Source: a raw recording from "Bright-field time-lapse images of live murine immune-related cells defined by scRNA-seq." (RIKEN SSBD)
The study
Single live mouse cells were filmed in bright field, then isolated by an automated cell picker and profiled by single-cell RNA sequencing, which gave each cell its type. One set covers three cell lines (T cell, leukemia, hematopoietic progenitor), the other primary blood CD4+ T, CD8+ T and B cells.

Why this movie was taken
It is one of many single-cell recordings pairing label-free images with a sequencing-based identity; it was not chosen for any event and may be uneventful. This cell was assigned to the leukemia line; the three lines were apparently imaged as a mixture (inferred from the file name). No treatment or control is recorded; medium, temperature and substrate are unknown. Nikon Ti2-E, 20x, one focal plane, greyscale; brightness is optical contrast and depends on focus, not a reporter. 30 frames, 1 min apart, 0 to 29 min. The field is a 32 x 32 µm crop, enlarged 4x (0.08 µm per pixel as shown), with fixed contrast. The crop appears to be re-centred on the cell in each frame (inferred), so travel across the dish cannot be read.

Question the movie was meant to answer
No specific question is stated; for description, do the cell's outline, shape and internal texture change over 29 min, and if so, how and when?

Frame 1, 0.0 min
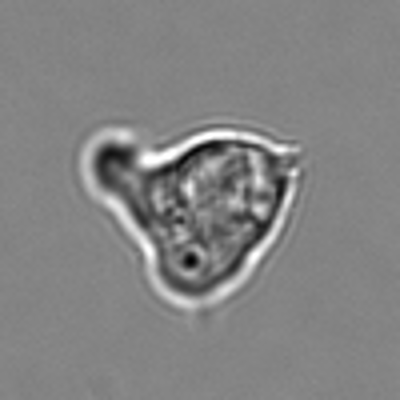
This is a single live mouse leukemia-line cell, an immature blood cell that grows without maturing. In such cells a large nucleus usually fills most of the body, and a thin shell of actin and myosin under the membrane sets the shape. Actin assembly pushes out pseudopods, myosin contraction pulls the rear in, and pressure can lift membrane off the cortex as blebs. The recording pairs label-free shape and texture with the cell's RNA profile, so the open question is how much this one cell remodels in half an hour.

At the start the cell is polarised and probably alive and active, not resting as a sphere. Its body, roughly 12 to 13 µm across, tapers into three corners, and one extends as a thick neck ending in a smooth, rounded lobe free of granules. That organelle-poor lobe fits a pseudopod or bleb, though a trailing uropod is possible; one frame cannot give direction. The opposite corner is drawn to a fine point, perhaps an adhesion or retracting tip. The mottled central area is probably the nucleus, with small granules gathered beside it. A dense round body over 1 µm wide in the third corner could be a lipid droplet or vacuole. The outline looks intact, without obvious fragmentation.

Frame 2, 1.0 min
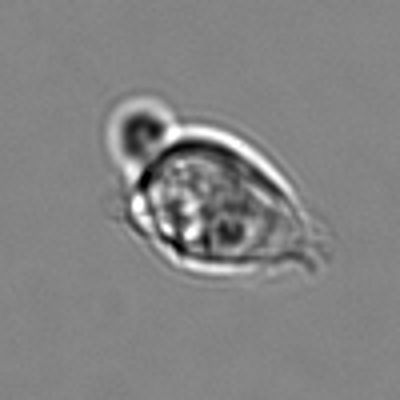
The cell has rebuilt its outline within a minute, which is fast enough for a live, contractile cortex. The three-cornered body has become a teardrop: the corner that held the dense round body has been drawn in, and the thick neck has shortened and narrowed so the smooth lobe sits as a knob against the body. Local actomyosin tightening at its base probably explains this.

The opposite end now thins into a faint, low-contrast sheet with fine ragged strands at its edge. This resembles a ruffling, actin-driven lamella, though retraction fibres of a withdrawing edge could look similar. Relative to a background speck, the cell has moved about 6 µm, obliquely away from the knob. That makes the sheet the likelier front and the knob more likely a uropod than a leading pseudopod, but one step cannot establish polarity, and a persistent bleb also remains possible.

Bright and dark granules now crowd nearer the knob side. The dense body is probably the broader, blurred spot beside them, so a focus shift may account for its apparent growth.

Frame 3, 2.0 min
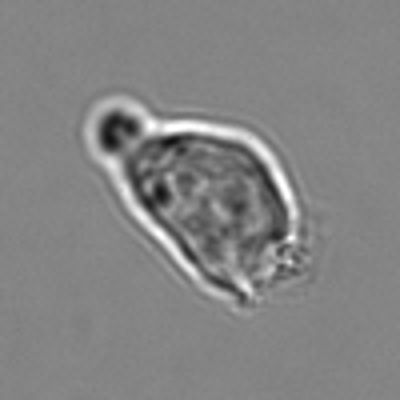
The cell is settling onto a single axis, with the smooth knob at one pole and the ragged sheet at the other, as expected of a polarised, possibly crawling blood cell. The sheet's tapered end has become a broad, blunt opening with a crumpled, finely textured rim between two corners, which fits actin-driven ruffling better than a withdrawing edge held by retraction fibres. Meanwhile the flanks have straightened, and the small bulge beside the knob has been absorbed, probably by cortical tension.

The knob keeps nearly the same size through a third frame, but its sharp pinch has relaxed and the flank now runs smoothly into it. Simple blebs in other cells usually retract within a minute or two, so this persistence favours a uropod. The latest step is short and sideways, about 2 to 3 µm, but the net shift since the start, about 5 µm against the background, is away from the knob.

The bright granules have faded and the dense body can no longer be followed with confidence; a compact dark spot near the knob might be it. Cell tilt or a focus change could explain this without organelle loss.

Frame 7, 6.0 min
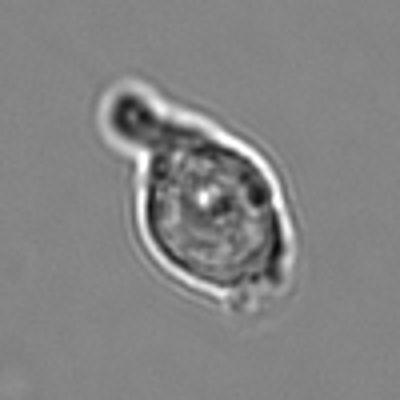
The cell keeps its polarity while repeatedly rebuilding its front, so the two poles behave very differently. Opposite the knob, the sheet narrows to a folded, loop-like ruffle at 3 min, fans out across the whole end by 4 min, stays broad and crumpled at 5 min, then shrinks to a small ragged tuft as the body rounds up at 6 min. Such minute-scale swings fit bursts of actin assembly followed by retraction.

Relative to specks in the background, the cell gains about 7 µm toward this ragged end in four minutes, despite a backward step of nearly 3 µm at 4 min. By 6 min a very faint, straight strand, at least 6 µm long, runs outward from the knob tip, back along the line of travel. It is probably a retraction fibre or membrane tether. A knob that trails and is stranded behind fits a uropod better than a simple bleb.

At 5 min, a deep waist splits off a round lobe beside the knob, then vanishes within a minute. Local actomyosin squeezing probably caused it; its rapid loss argues against cell division. A dense body now lies along one flank, but its identity with the earlier one is unproven.

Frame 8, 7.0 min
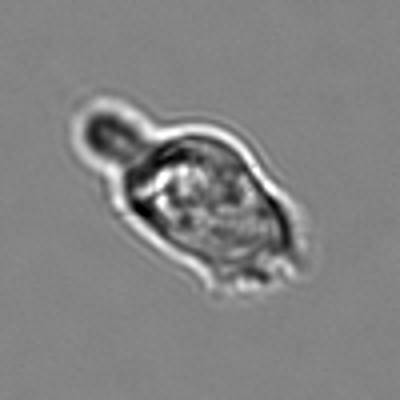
The cell re-extends its front after rounding up at 6 min, another turn of the protrusion-retraction cycle on the same axis. The small ragged tuft has spread into a broad, crumpled rim between two corners, probably through renewed actin assembly, and the body has lengthened toward it. Against the fine background texture, the cell jumps about 11 µm in this direction within the minute, so the broad rim leads and the knob trails. One flank now dips inward just behind the rim, much shallower than the waist at 5 min, which suggests mild local cortical tightening or simply the change in body shape.

At the rear, the knob keeps its size but its neck is shorter and it lies closer to the long axis, so the persistent rear structure can still swing and shorten. Travel with a ruffling end ahead looks like crawling, although drift in moving medium could add to the distance.

Bright granules and dark patches now crowd at the base of the knob, as at 1 min. In other crawling leukocytes, lysosomes gather toward the uropod (PMC8184920), which agrees with this rear, although focus or cell tilt could exaggerate the contrast. The dense flank body is no longer identifiable, which does not show that it was lost.

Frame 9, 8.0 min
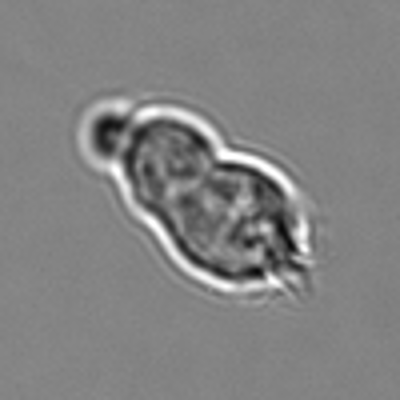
The cell squeezes its middle again, probably through a band of cortical actomyosin, while it keeps travelling. Last minute's single oval body becomes two broad lobes, with a deep notch in one flank and a shallower dip in the other, and the body stretches to about 17 µm. A waist also formed at 5 min and was quickly lost, so this looks like recurrent contraction rather than division. Cytoplasm, or part of the nucleus, has probably been pushed into the rounded lobe beside the knob, but the nuclear boundary is not clear. The knob sits tightly against this lobe and projects less, yet it is no narrower, so the lobe has probably swallowed its neck rather than drained it.

At the other end, the broad rim has collapsed into a narrow tuft of fine strands. The cell still advances about 12 µm against the background in roughly this direction, so the tuft marks a narrowed front, not an adhesive rear. The bright granules at the knob base are gone, and the strongest granular contrast now lies behind the tuft. Even allowing for tilt or focus, this makes granule position a poor guide to front and rear in this cell.

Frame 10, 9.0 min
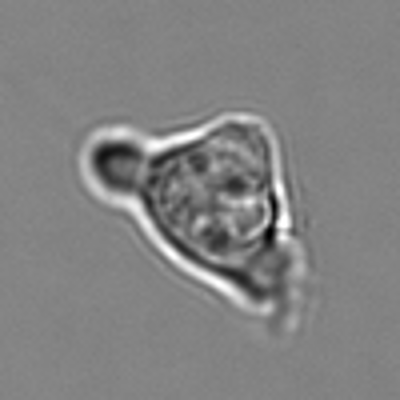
The cell has released its middle squeeze within a minute while moving on another 7 µm or so toward its ragged end. The two-lobed body is now a single three-cornered one, so the 8 min waist was a second transient contraction, not division. A new blunt shoulder stands out on the flank away from the knob, probably where cytoplasm or the nucleus was pushed as cortical tension shifted.

The knob, about 4 µm across inside its rim, stands clear of the body again, still smooth and free of granules, with the faint strand running back from it. It looks fuller mainly because the lobe that crowded its base has gone; its width has changed by little more than the image can resolve, so fluid exchange with the body is not shown.

At the leading end, the fine strands have given way to a faint, veil-like sheet beyond a tapering corner. Renewed spreading at the end that leads favours a ruffling lamella over a retracting edge. Several dark spots, 1 to 2 µm wide, now lie in the rounded central region. They could be nucleoli or condensed chromatin within the nucleus, or overlying granules brought into focus.

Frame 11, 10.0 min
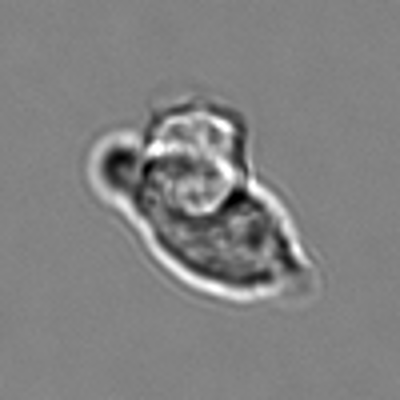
The cell has thrown out a broad new lobe, about 7 to 8 µm wide, from the flank beside the knob, where the 9 min shoulder has been reshaped. Such rapid growth probably reflects cortical contraction driving cytoplasm through a yielding part of the cortex, with actin assembly possibly helping. The lobe's edge is dark while the body's is bright, so it probably sits at a different height. The rounded outline inside the body may be its overlapping base or a displaced nuclear edge. Cell tilt, or a second cell lying on top, cannot be excluded.

The lobe is not a new front. Against the background, the cell advances about 12 µm this minute, nearly opposite to the side on which the lobe stands out. The knob keeps its place at the rear and nearly its width, although the lobe crowds its base. At the leading end, the veil has shrunk to a small, smooth fringe, so the cell made one of its longer steps with little visible lamella in the plane of focus.

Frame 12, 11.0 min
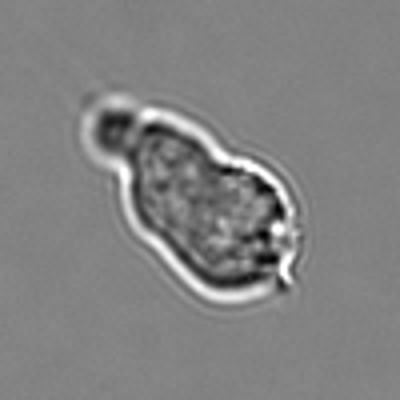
The cell has lost its side lobe within a minute and returned to one elongated body, with the knob at one pole and the ragged edge at the other. Its rim now looks alike along both flanks, so the lobe was probably reabsorbed as pressure eased, or that end had lifted or tilted and has settled back. A second cell lying on top is now less likely, since none remains nearby.

The cell advances about 13 µm against the background in this minute, its longest forward step so far, along its long axis with the knob behind. The knob stays about the same size, and the faint strand still runs straight back from it. A shallow dip in each flank suggests mild cortical tightening, far short of the 8 min squeeze.

At the leading end, the smooth fringe has become a blunt, crumpled edge with a short spike, with a bright granule and dark patches just behind. Because this edge faces the direction of travel, ruffling explains it better than retraction from a rear adhesion.

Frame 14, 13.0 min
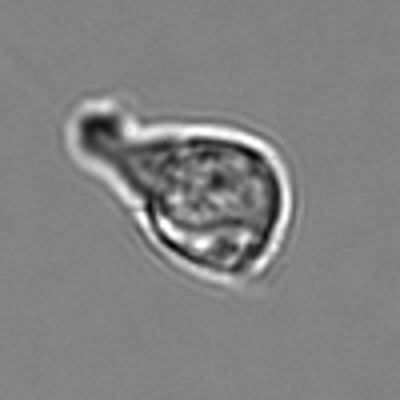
The cell first relaxes, then adds a new compartment to one flank, while gaining about 14 µm more in the same direction over two minutes. By 12 min the flank dips have smoothed out, leaving an oval body, so the 11 min tightening was brief. Its ragged leading edge has meanwhile shrunk to a small tuft, and by 13 min only a faint fringe remains.

At 13 min a crescent about 10 µm long and 3 µm deep lies beyond a sharp internal arc, with a step in the outline where it joins the flank. The arc continues the line of the neck flank, so it may be the former cell edge: either old cortex left behind a bleb-like lobe, or the edge of a ruffle folding over the body. A displaced nuclear boundary is also possible. Bright and dark material inside the crescent means it is not a plain, clear bleb.

The knob now joins the body through a broad, tapering neck, probably as cortical tension shifts or the rear is stretched behind the advancing body. Its faint strand lies along the line of travel, as expected of a fibre or tether drawn out behind a uropod.

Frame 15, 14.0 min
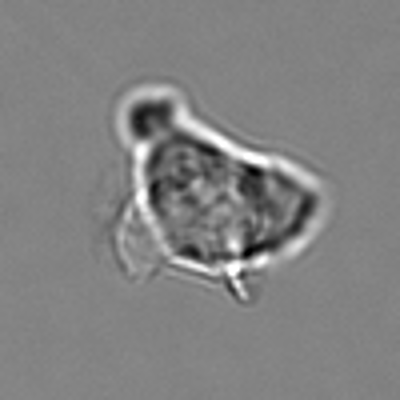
The cell has dismantled its crescent within a minute and spread three separate protrusions, and its travel nearly stops: it shifts only 1 to 2 µm, after about 10 µm in the minute before. Protrusions pulling in different directions may have stalled it. The sharp internal arc is gone, and on the same side, just below the knob, a faint veil about 3 to 4 µm wide now lies outside the body's bright margin. Its low contrast and lack of granules suggest a thin, actin-supported lamella. The crescent may have been this ruffle folded over the body, now unfolded flat, which fits better than a displaced nuclear edge; a collapsed bleb plus a separate new sheet remains possible.

A stiff-looking spike about 2 to 3 µm long projects from the ragged end, with a bright granule at its base. It could be a filopodium, a retraction fibre or a ruffle seen edge-on.

The body has also pushed a blunt, thick-rimmed corner out to the other side, probably by shifting cytoplasm as the cortex tightened elsewhere. The knob keeps its size, but its long neck has shortened almost completely, so last minute's stretch was reversible, as if the rear caught up while the front lost its lead.

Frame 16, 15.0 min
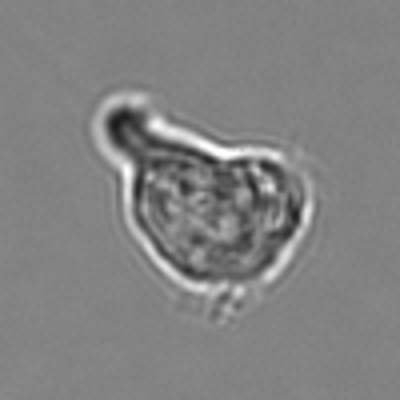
The cell has withdrawn its scattered protrusions and rounded its body, while the knob has drawn out again. The veil is gone and the bare flank has not advanced to fill its place, so the sheet was probably retracted or folded back as actin disassembled. The stiff spike has given way to a short ragged tuft within a minute, which fits a ruffle seen edge-on or a collapsing filopodium better than a taut retraction fibre.

The knob and its neck now form a smooth finger about 4 to 5 µm long, openly continuous with the body, so the neck keeps alternating between short and long.

The blunt corner has rounded off, with a shallow notch in the flank between it and the knob. Bright granules fill this side, outside a curved boundary that probably marks a nucleus 9 to 10 µm wide. If so, the nucleus occupies the knob side and organelles sit in a lateral pocket, supporting cytoplasm rather than nucleus in that corner. The granules favour neither pole as the rear.

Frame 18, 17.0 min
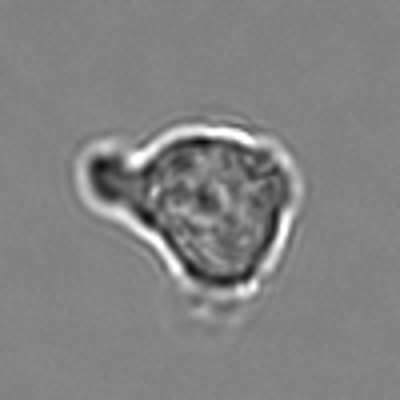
The cell stretches into a tapered, spiked body and then recoils within a minute, so its cortex can deform strongly and recover. At 16 min the side that held the granular pocket is drawn into a narrow extension ending in a straight, tapering spike about 4 µm long. A notch separates this extension from a rounded, finely textured lobe, probably mostly nucleus. Granules and a dark body about 1.5 µm wide lie on the extension's side, supporting organelle-rich cytoplasm there.

Travel is still stalled at 16 min, with a step of only about 1 µm backward, then resumes with about 9 µm away from the knob by 17 min. The spike therefore lies at the end that leads, and is more likely a rolled or edge-on ruffle, or a forward adhesion, than a trailing tail. By 17 min it has gone, the notch has smoothed out, and a faint, wider veil lies beyond the end away from the knob. Probably the cell folded back or released the spike while actin spread a new sheet, but one-minute sampling cannot show whether the spike became the veil.

The knob is tightly pinched at 16 min, then opens through a broad neck at 17 min while persisting at the rear throughout.

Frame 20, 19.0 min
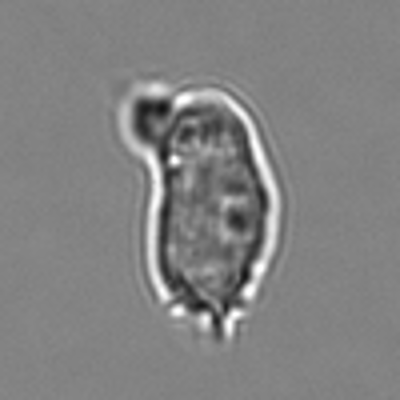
The cell folds sharply, then straightens to its longest form since 8 min, probably as cortical tension around the flanks squeezes cytoplasm lengthwise. At 18 min a straight refractile band about 7 to 8 µm long separates a granular crescent beside the knob from a rounded, finely textured region, probably nucleus. The band could be a membrane fold, the edge of an overlapping lobe, or the nuclear boundary. It vanishes within a minute, which argues against a division septum.

By 19 min the body has narrowed from about 11 to 9 µm and lengthened from about 13 to 17 µm. Its path has also turned, with a step of about 8 µm that points down the new long axis, so the elongated cell is advancing front first. Meanwhile the veil becomes a broad, crumpled opening at 18 min, then gathers into folds converging on a short spike at that leading end. This favours a folded or rolled ruffle for such spikes rather than a trailing tail.

A dark body with a bright surround now lies near one flank, perhaps a vacuole or droplet. The knob stays similar in size, again tightly apposed to the body and set to one side of its rear.

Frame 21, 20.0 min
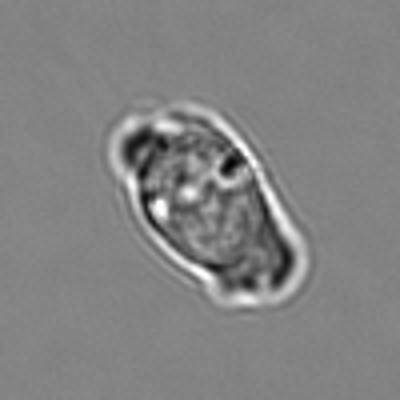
The cell turns its long axis and replaces the ragged tip with a broad, rounded lobe, keeping most of the length gained at 19 min, and advances another 8 µm with this smooth end leading. The folds and spike are gone. In their place is a smooth-edged end about 8 µm wide, with a slight step where it meets one flank. Probably the ruffle has folded in or retracted and cytoplasm has filled the tip, driven by cortical pressure, actin assembly or both. A raised end seen at a different height could also look smoother. A blunt, pressure-filled front would let the cell advance without an obvious ruffle.

The knob now sits broadly against the body and projects less, though a dark arc still marks its base, and the faint strand still runs back from this pole. A dark, rod-like body with a bright surround, probably the one seen at 19 min, lies about 3 µm nearer the knob, while the bright granule by the opposite flank seems slightly farther from it. Such opposite shifts suggest the contents or whole body rolled, rather than simple flow toward one pole.

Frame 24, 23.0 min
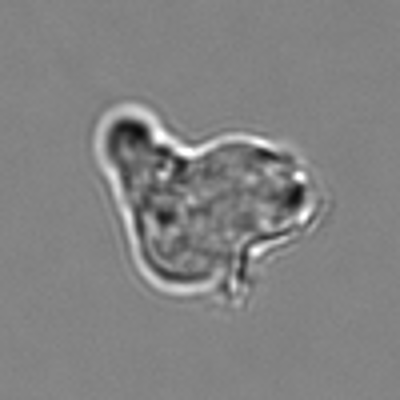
The cell reopens its ragged end, then loses ground and bends into a three-armed shape. At 21 min the smooth lobe has given way to crumpled folds and a dark, pointed corner as the cell advances about 4 µm, so smoothing at 20 min was brief. By 22 min the body has shortened into a flask with a broad, ruffled rim, and the knob has drawn out on a wide neck. In that minute the background shows the cell displaced about 26 µm backward, roughly along the line of the strand, and about 12 µm further back by 23 min. This is too fast, and too contrary to its ruffled end, for ordinary crawling; recoil of a stretched tether behind the knob is possible, but so is movement of the dish itself.

At 23 min a lobe about 8 µm wide swings out sideways, leaving a cleft with a narrow, frayed strand about 3 to 4 µm long. This strand could be the gathered ruffle or a front adhesion pulled out as the cell moved back. The lobe ends in dark and bright granules with a faint outer fringe, perhaps a second ruffling site. Fine texture runs unbroken between the arms, which looks more like remodelling than division.

The dark rod looks round by 21 min, supporting rolling or tilt, but its identity at 23 min is uncertain.

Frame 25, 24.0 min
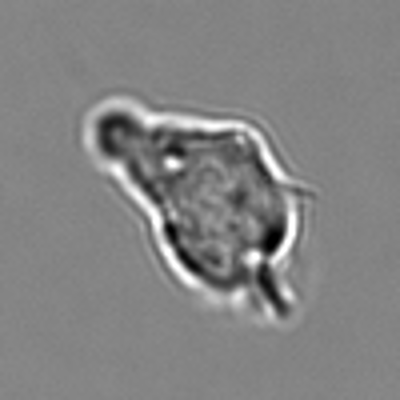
The cell has pulled in its side arm and closed the cleft, probably as cortical tension drew the lobe back into one compact body. The rapid merger supports the remodelling reading at 23 min rather than division. Its backward displacement has almost stopped, with only about 3 µm more. Finely textured material, probably mostly nucleus, now fills the centre, and the knob is rounder on a narrower neck.

The frayed strand seems to have become a straight, thick spike about 4 to 5 µm long and 1 µm wide. That is broad for a single filopodium, so it is more likely a rolled ruffle or a drawn-out adhesion. If it is the same strand, it has outlasted earlier spikes. Because the cell has been moving back toward its knob, an adhesion at the ragged end would be stretched just now, so a tether is more plausible here than for the earlier spikes.

A second, hair-thin strand, about 2 to 3 µm long, projects where the lobe withdrew. It could be a retraction fibre, a filopodium or an edge-on ruffle. A dark body and a bright granule sit at the spike's base, perhaps the lobe's granules carried inward. Behind the knob, the faint strand is still present.

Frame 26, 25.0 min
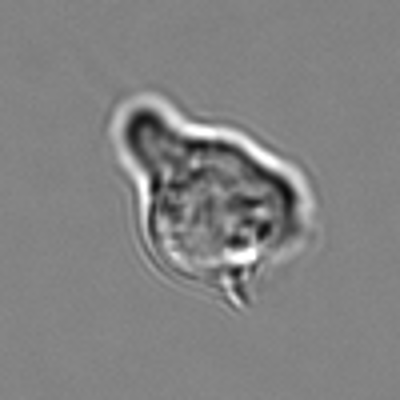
The cell rounds up its body, probably as cortical tension evens out, and resumes travel away from the knob, gaining about 10 µm in a minute while shifting protrusion to the corner beside the spike. The straight spike has shortened to a curved, tapering tuft about 3 µm long with paired bright and dark strands. It lies on the leading half of the cell and now looks like a gathered ruffle, not a taut trailing tether.

The hair-thin strand is gone. A blunt corner bulges near its former site, with a faint fringe beyond it that may be a small new lamella; this corner faces the new direction of travel. The knob has become a smooth finger about 4 µm wide, opening broadly into the body, another reversible neck change, and the faint strand still runs back from its tip.

Dark bodies and a bright patch now crowd just inside the tuft, while the bright granule near the knob has faded. Organelles may have gathered there, but the opposite flank has also lost its bold bright rim, so tilt probably contributes. The granules therefore do not identify a rear.

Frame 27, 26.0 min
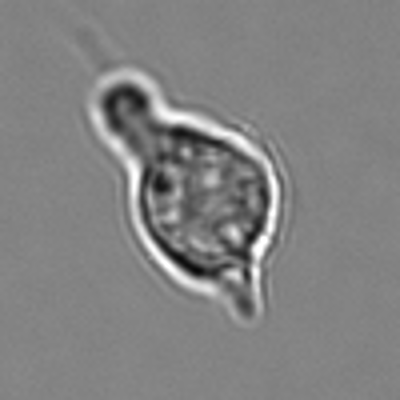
The cell pulls itself into a lemon shape with a process at each pole, probably because even cortical tension compacts the body while both ends stay drawn out, and advances another 7 µm away from the knob. The blunt side corner and its fringe have been absorbed, leaving an oval about 10 to 11 µm wide. The frayed tuft is now a smooth-edged finger about 3 µm long. Being at the leading end, it fits a ruffle gathered into a solid process better than a trailing tail.

The knob has lengthened to about 5 to 6 µm, and the strand behind its tip, only a faint line on the same axis in earlier minutes, is suddenly dark and thick over at least 5 µm. Membrane or cytoplasm may have been drawn into its near end, the tether may have slackened and thickened, or this part may have come into focus. A strand that persists on the side away from travel is good evidence for the knob as a trailing uropod with a retraction fibre or tether.

The dark bodies by the tuft are gone, and one about 1.5 µm wide lies near the knob. Bold rims on both flanks suggest the cell tilted or rolled, so transport is unproven.

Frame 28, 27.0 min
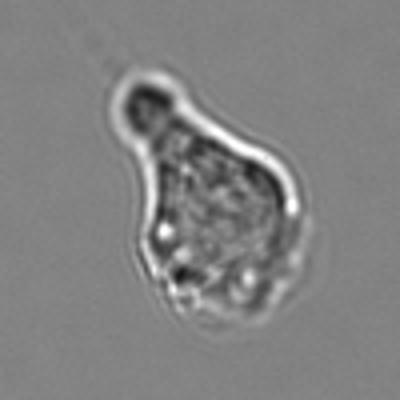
The cell opens its narrow finger into a broad front within a minute, probably through renewed actin spreading as cortical tension relaxes at that end, and advances about 7 µm toward it. The lemon shape becomes a flask: the end opposite the knob is now a blunt, low-contrast rim about 10 µm wide, with a small crumpled knot at one corner and a faint fringe beyond. This fits a gathered ruffle unfolding, though the finger could have retracted while a separate sheet spread.

The knob has shortened, and its neck now flares smoothly into the body. The strand behind its tip is fainter than at 26 min and broken into separate dark beads, so it may be thinning, breaking up or leaving focus. A spreading front, travel toward it and a stranded knob behind together make the knob most likely a uropod.

A bright granule and a dark body now lie along one flank near the opened end. Neither can be matched confidently to the dark body seen near the knob at 26 min, so organelle transport remains unproven.

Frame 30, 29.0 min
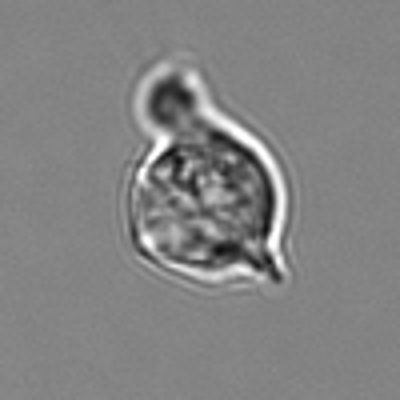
The cell collapses its broad front and rounds up again, probably as actin in the sheet disassembles and cortical tension pulls the margin in. By 28 min the wide rim has shrunk to a short, thick rod and a small crumpled edge between it and one corner, and the cell moves only about 2 µm. By 29 min these are replaced by one tapering spike about 2 to 3 µm long on a nearly round, 11 µm body, which has advanced another 7 µm. A sheet gathering into a spike at the leading end again favours a folded ruffle.

The knob persists behind on a short, open neck; the strand beyond it is faint at 28 min and not reliably seen at 29 min, when little background remains in view behind it. The internal texture coarsens and a dark body lies at the spike's base; rounding, tilt or focus could explain both.

Over 29 min the outline changed nearly every minute without lasting division or fragmentation: a persistent trailing knob opposite a repeatedly rebuilt ragged end, with brief side lobes and squeezes. The cell travelled away from the knob for most of this time, in bursts of up to about 13 µm per minute, interrupted by a stall at 14 to 16 min and a backward displacement at 22 to 24 min.

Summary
This leukemia-line cell behaves like a live, polarised, travelling blood cell whose soft body is reshaped nearly every minute, probably by actin assembly at its edges and actomyosin tension around its flanks. It keeps a smooth, granule-poor knob, 3 to 4 µm wide, at one pole in every frame, while the neck lengthens and shortens. Roughly opposite, a ragged, probably ruffling edge cycles between broad sheets (2, 4, 7, 27 min) and narrow tufts or spikes (6, 8, 16, 24, 29 min).

Although the view follows the cell, background specks and texture slide past it and reveal its path. It moves away from the knob, about 107 µm net by 21 min (5 µm per minute on average, up to 13), stalls at 14 to 16 min, is displaced about 40 µm back at 22 to 24 min, then advances about 31 µm more. From 6 min a faint straight strand trails from the knob in most frames. The knob is therefore most likely a uropod and the ragged end the front. Brief, reversible distortions include waists at 5 and 8 min, a side lobe at 10 min, a crescent at 13 min, scattered protrusions at 14 min and a three-armed shape at 23 min. The body is longest, about 17 µm, at 8 and 19 min and ends nearly round, about 11 µm across. It neither divides nor fragments.

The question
The movie answers the outline and shape parts clearly: the cell changes both at nearly every one-minute step, with no steady trend. It goes from three-cornered (0 min) to two-lobed (8 min), to a body with a separate thin veil and spike (14 min), to three-armed (23 min) and nearly round (29 min). Most distortions reverse within one or two minutes, while the knob persists at the rear.

Internal texture is answered only partly. Granules, dark bodies and probable nuclear boundaries appear, shift and vanish, but a single focal plane cannot separate their movement from tilt or rolling. The causes are not answered: actin, myosin and adhesion are unlabelled, and crawling cannot be fully separated from drift in the medium.

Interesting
1. The knob trails and outlasts every other protrusion, and a strand extends behind it. Migrating leukocytes normally have a lamellipodium in front and a uropod behind (PMC2808253), and another leukemia-line cell in this dataset also moves with a similar knob behind it. I am fairly confident it is a uropod, less so of the strand's nature. Uncropped tracking, with labelled membrane, F-actin and ezrin or CD44, would test both.

2. The cell is displaced about 26 µm backward between 21 and 22 min, roughly along the strand's line, and about 12 µm more in the next minute. A stretched tether may have recoiled, or the dish may have shifted. I am confident of the displacement relative to the background, unsure of the cause. Full-field frames a few seconds apart would show whether neighbours moved too.

3. Travel nearly stops at 14 to 16 min, when protrusions are scattered or the body is spiked, and resumes once a single front returns. Competing fronts may stall the cell, but this happened only once. Sheets and spikes also alternate at the leading end, most clearly from 26 to 29 min, as if one ruffle folds and reopens. Fast three-dimensional actin imaging, with interference reflection microscopy for adhesion, would test both ideas.

